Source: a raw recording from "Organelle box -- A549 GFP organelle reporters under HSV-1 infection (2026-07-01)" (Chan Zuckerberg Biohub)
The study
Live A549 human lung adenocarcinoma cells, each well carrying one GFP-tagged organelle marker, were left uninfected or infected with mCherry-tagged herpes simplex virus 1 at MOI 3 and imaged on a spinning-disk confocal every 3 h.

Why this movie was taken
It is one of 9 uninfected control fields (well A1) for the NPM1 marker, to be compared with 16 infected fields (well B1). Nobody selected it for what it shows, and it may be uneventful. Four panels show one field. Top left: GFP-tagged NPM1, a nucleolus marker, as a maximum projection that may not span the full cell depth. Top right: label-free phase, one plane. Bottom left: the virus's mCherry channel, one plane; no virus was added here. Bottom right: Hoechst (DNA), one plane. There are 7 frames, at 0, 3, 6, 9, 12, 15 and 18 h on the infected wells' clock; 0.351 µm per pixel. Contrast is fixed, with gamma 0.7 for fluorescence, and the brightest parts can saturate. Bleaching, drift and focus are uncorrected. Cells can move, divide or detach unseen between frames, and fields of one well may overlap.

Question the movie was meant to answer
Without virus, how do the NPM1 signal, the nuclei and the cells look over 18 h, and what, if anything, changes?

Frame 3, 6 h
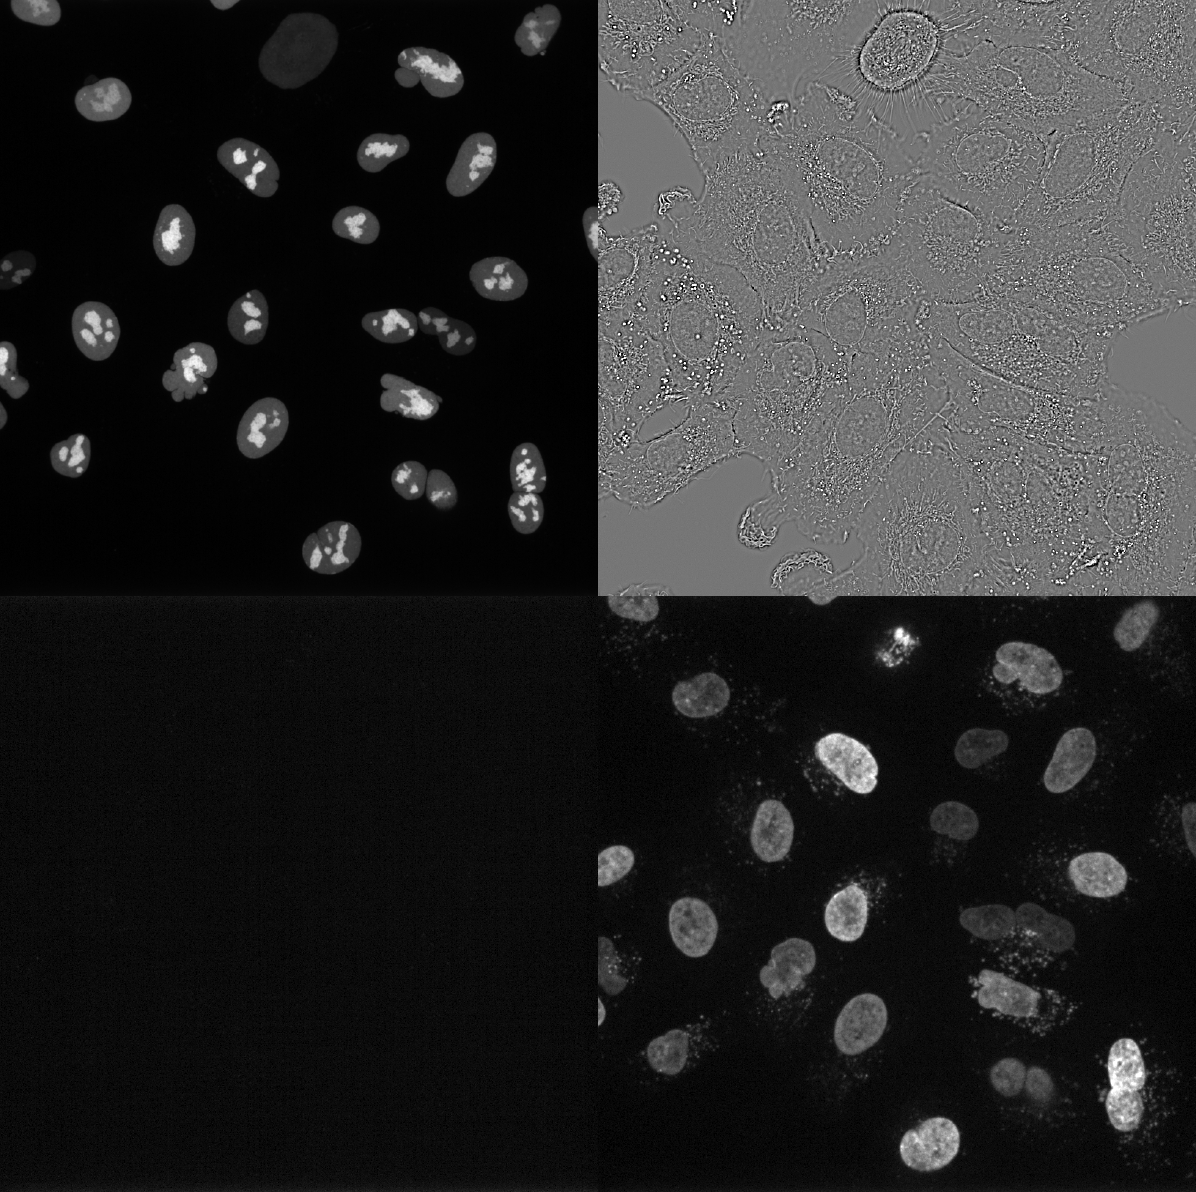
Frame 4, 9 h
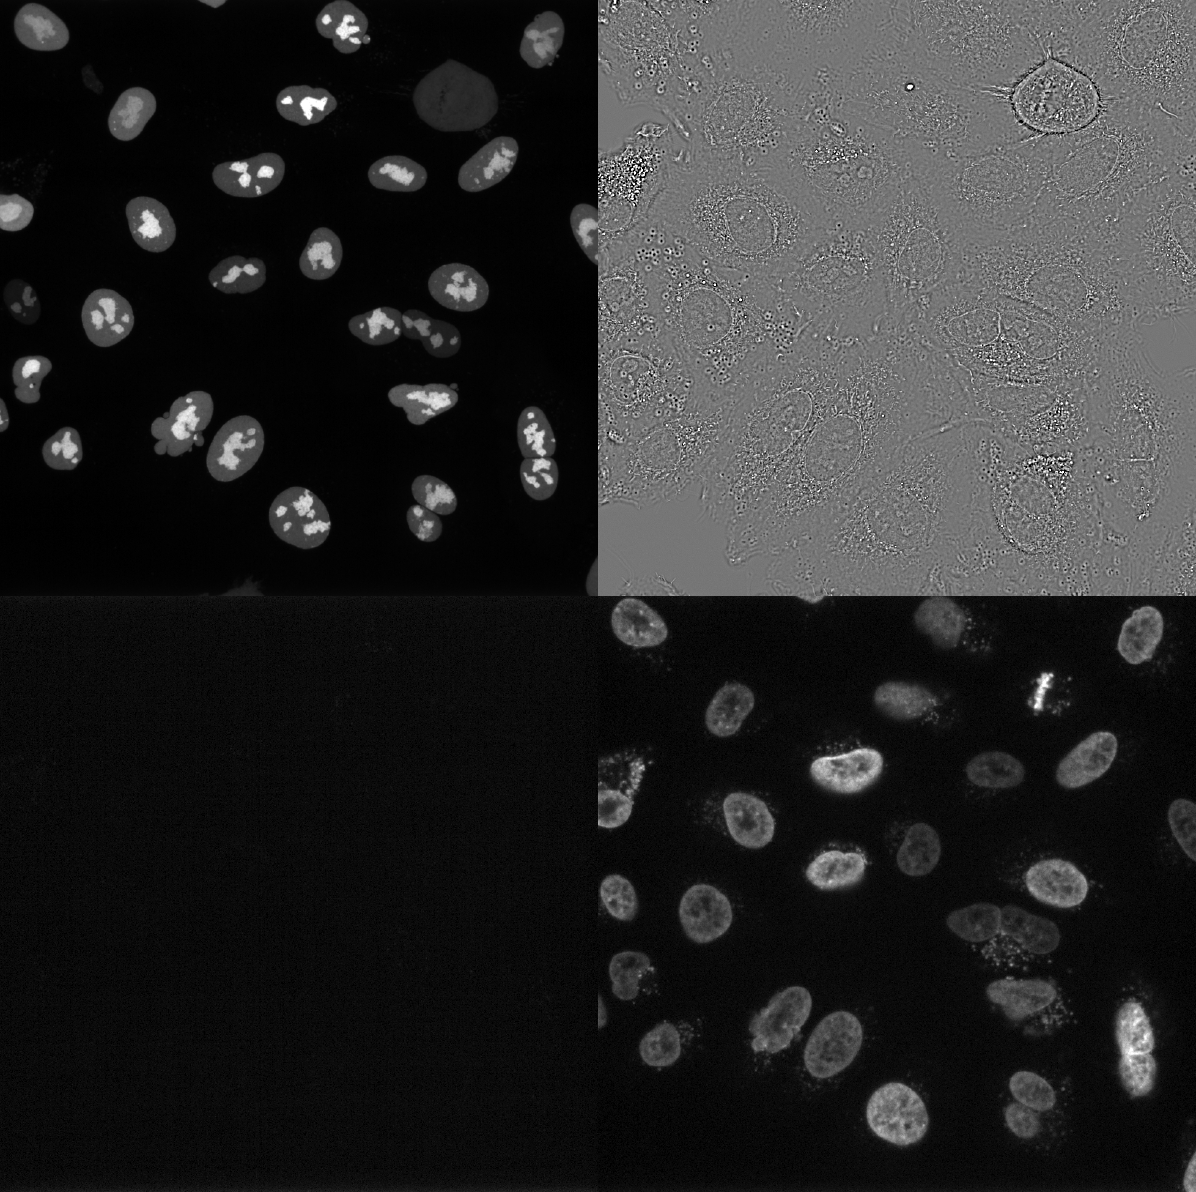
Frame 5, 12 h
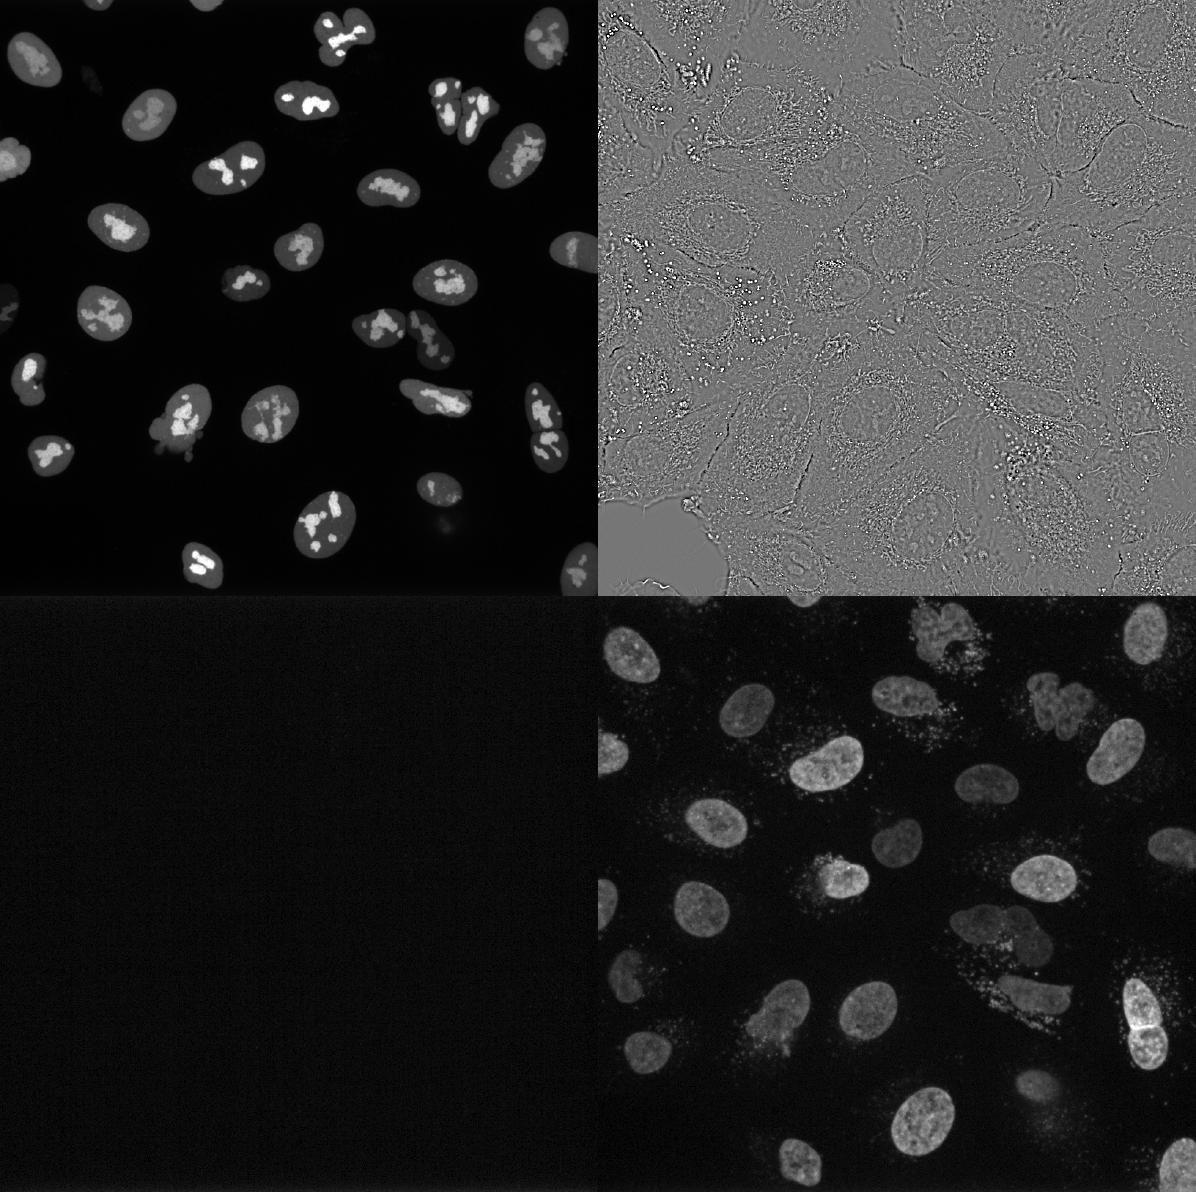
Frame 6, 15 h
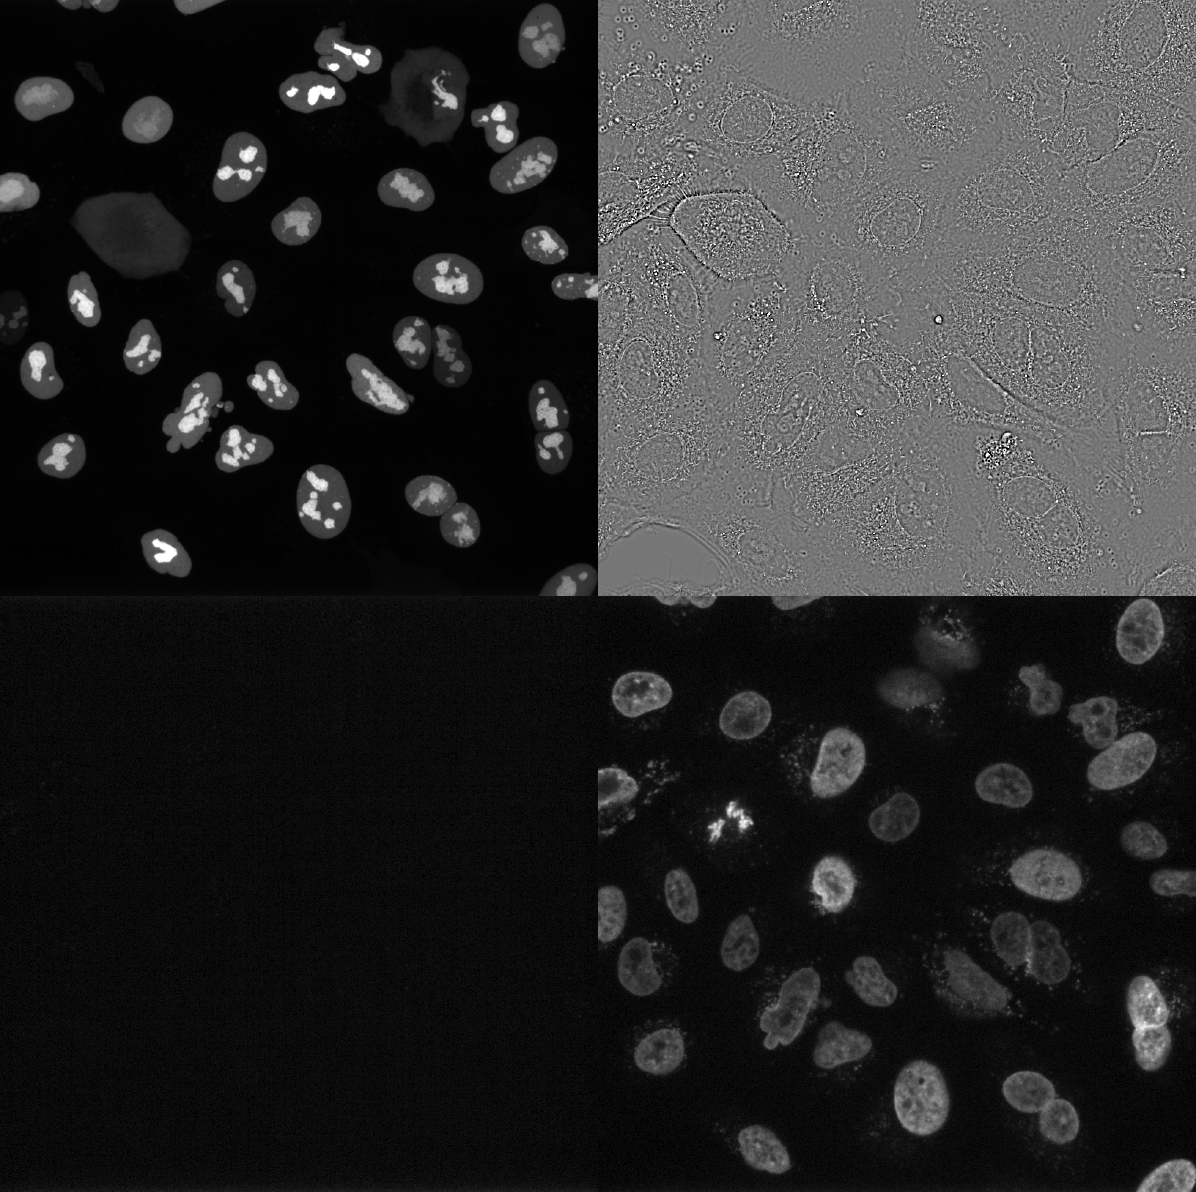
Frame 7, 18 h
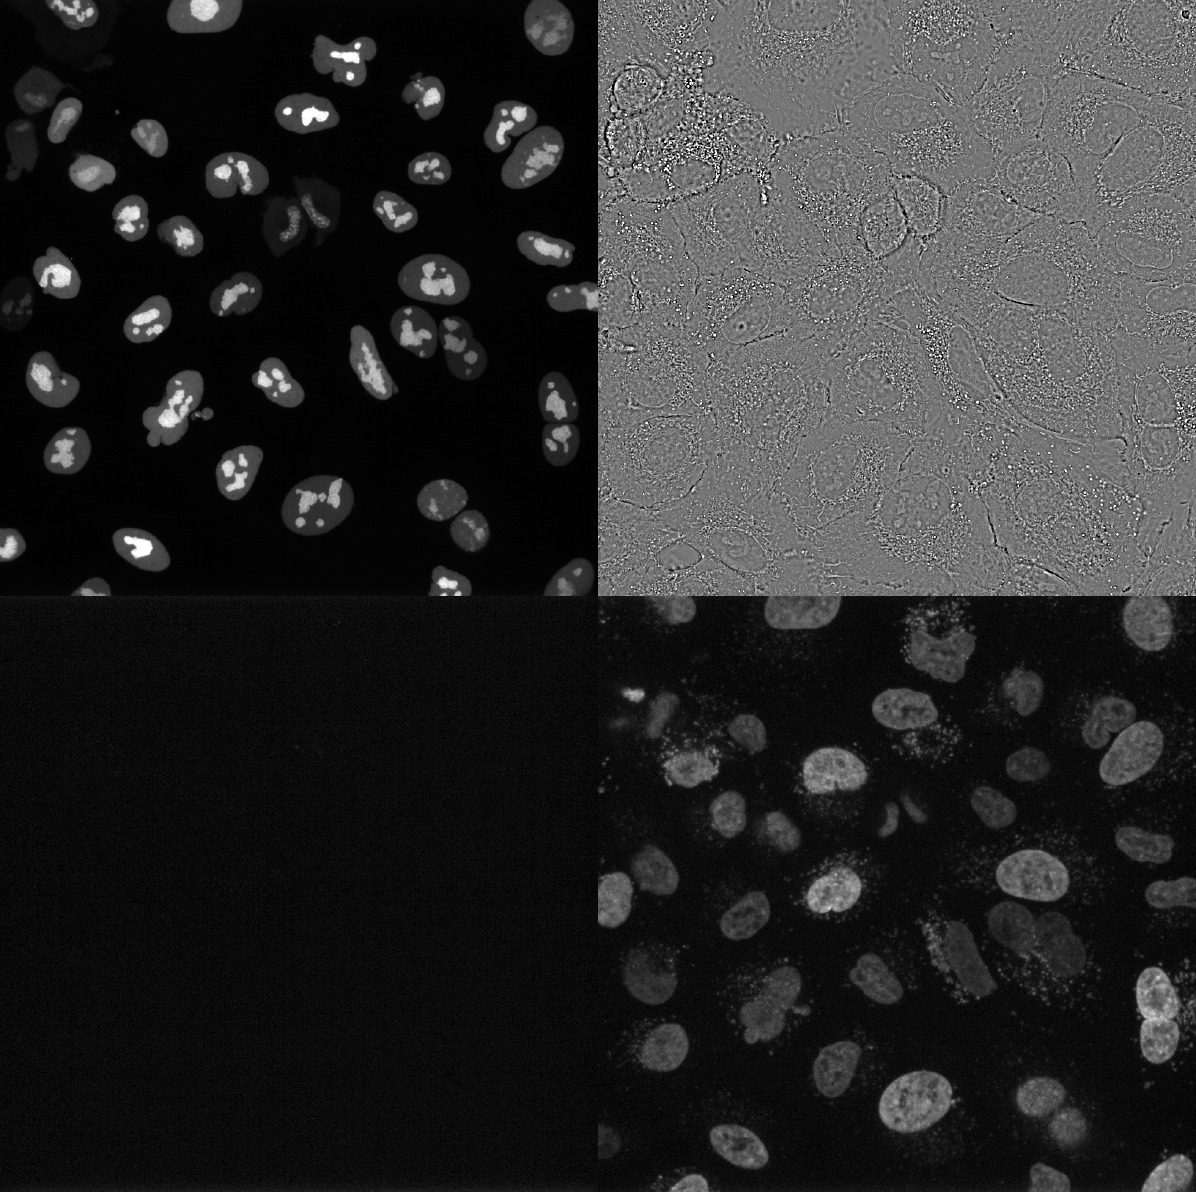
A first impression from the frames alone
Loosened, stranded or low-contrast nucleoli precede division in three of three nuclei, before obvious chromatin condensation. Seen: at 12 h a central nucleus has NPM1 drawn into thin strands, a left nucleus loses contrast in its branching nucleolus, and a right-edge nucleus holds a weak strip. By 15 h each is replaced by two smaller nuclei with compact nucleoli. Hoechst at 12 h shows no obvious condensation. Inference: nucleolar loosening may start in late G2 and act as a pre-mitotic marker. Prophase is normally short relative to 3 h sampling, so catching three at once suggests either a longer G2 loosening or partial synchrony. The pattern was noticed after the outcome was known, so it needs a blind test.

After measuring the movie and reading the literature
Nucleoli loosen before cells visibly start dividing
In uninfected lung cancer cells, NPM1 partly leaves the nucleolus for the rest of the nucleus in the last few hours before division (clear in 10 of 11 measurable nuclei that had become two by the next image), with no strong DNA condensation yet visible.

Limits first. Whether this loosening belongs to G2 or to prophase cannot be settled here: frames are 3 h apart, Hoechst is one plane, and there is no cell-cycle reporter. All uninfected fields share one well. 'Three of three' does not become a general rule: of 24 measurable division parents in four fields, 15 show a clear fall.

Before a human cell divides, it takes its nucleolus apart. The first reader saw three nuclei at 12 h with stranded or faint NPM1 nucleoli that had become pairs by 15 h. All three replacements are visible, and an automatic split-finder blind to nucleolar contrast recovers two; the third is at the frame edge.

I segmented every nucleus in four fields, measured nucleolar-to-nucleoplasmic NPM1 automatically, and compared each nucleus with itself 3 h before. Parents that were a re-formed pair one frame later had lost about 22% of their contrast (n=11), against none in 317 non-dividing steps (AUC 0.05, p=3e-7). Ten of eleven fell more than every non-divider in their own field and frame; one did not fall. The three unseen fields alone agree (n=8). NPM1 dropped in the nucleolus and rose in the nucleoplasm, so it moved. The result survives a segmentation-free measure, removal of saturated nuclei and restriction to shrinking nuclei. Raw stacks were unavailable, so a height effect on the projection is unlikely rather than excluded. Stranding is weaker: outlines become more irregular, thickness does not reliably fall.

The change deepens near mitosis. Parents imaged earliest, such as the compact nucleus at (118,226), changed little (-0.10, n=4), telophase parents likewise (-0.10, n=6), and pair parents most (-0.25). One frame earlier the pair parents showed only -0.06. Class counts suggest the loosened nuclei were within roughly 1.7 h of mitosis, which hints at, but does not prove, a phase longer than textbook prophase.

Hoechst showed no significant change. My texture measures find all four mitotic figures but do not flag early-G1 chromatin, and one leans towards more texture in the parents (p=0.10). Strong condensation is excluded; slight condensation is not.

Nor is loosening specific. Infection lowers nucleolar contrast across a whole field (4.18 to 1.16), without pairing in most nuclei by eye, and 13 of 317 uninfected non-dividers pass the same cut.

Much is known: NPM1 is among the first proteins to leave chromatin in early prophase of synchronised chicken cells (PMC8823707), and mitotic phosphorylation weakens its condensation (PMC9106583), a mechanism not tested here. What remains is a measured fall by light microscopy in unsynchronised A549 cells; my search was limited and missed the classic kinetic study. NPM1 with PCNA or cyclin B1 every 5-10 min, in several wells, would decide.

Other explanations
1. Prophase disassembly only, with early condensation missed by one Hoechst plane: about 45%. For: A_1_2 frame 4 #11 (ratio 3.09 to 1.57, rounded) looks like late prophase; local Hoechst texture leans upward (p=0.10), and the measure misses slight condensation. Against: 10 of 11 caught loosened seems too many for a stage usually given as 10-30 min (general knowledge).
2. Selection after knowing the outcome: rejected for the contrast claim; contrast was measured automatically and holds in three unseen movies. Division labels were mostly by eye.
3. Projection, rounding, saturation, focus, bleaching: unlikely. Non-divider ratio does not track area (rho=-0.07, p=0.20); among shrinking nuclei AUC is 0.03 (7 v 90); without saturated pixels 0.045 (11 v 224); a segmentation-free p95/p25 measure gives 0.04. Correction is within frame. The stored maximum projection could still change with height, and raw stacks are not available to exclude that. Defocus explains a few false drops.
4. Wrong lineage: unlikely overall. The automatic split-finder alone gives n=19, AUC 0.13, p=5e-8; it includes mis-split lobed nuclei, and misses 4 sure or likely re-formed pairs besides an edge one.
5. Synchrony: not needed; A_1_6 shows four divisions in one interval. Not formally tested.
6. Nucleolar stress: about 5%; the cells divide and rebuild bright nucleoli.

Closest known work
Nearest, passages read: PMC8823707. Chicken DT40 cells released from a late-G2 CDK1 block; nucleolar and ribosome-biogenesis factors, with NPM1, leave chromatin in earliest prophase, before condensation and 'long before morphological changes are evident in the nucleolus' by microscopy. Same: early exit of NPM1. Differs: synchronised cells, minutes, chromatin proteomics. Left as new: a light-microscopy fall in NPM1 contrast in unsynchronised A549 cells, visible at 3 h sampling.
PMC9106583 (passages read): mitotic phosphorylation suppresses NPM1 phase separation; NPM1 disperses in prophase. Mechanism, without a G2 time course in the passages read.
PMC9834050 (passages read): hiPSC organelle atlas comparing interphase, prophase and prometaphase; no G2 kinetics in the passages read.
PMC4032110 (passages read): Ki-67 and nucleolar proteins at the prophase-prometaphase chromosome periphery.
PMC11962124 (opened): no match for nucleolus or NPM1.
The classic live nucleolar-breakdown kinetics paper was searched for and not found in this library; it may already contain this result.

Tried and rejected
Single-frame contrast predicts less well (AUC 0.23) because nuclei differ in NPM1 level. Thickness does not predict. The first split-finder failed for a missing function; a linear programme replaced it. Several large 'non-divider' drops are tracking swaps, micronuclei, fragmented nuclei or defocus. A_1_2 frame 6 #38 was a division missed by eye and found because contrast flagged it; it was kept out of the 11-nucleus test and its earlier link is uncertain.

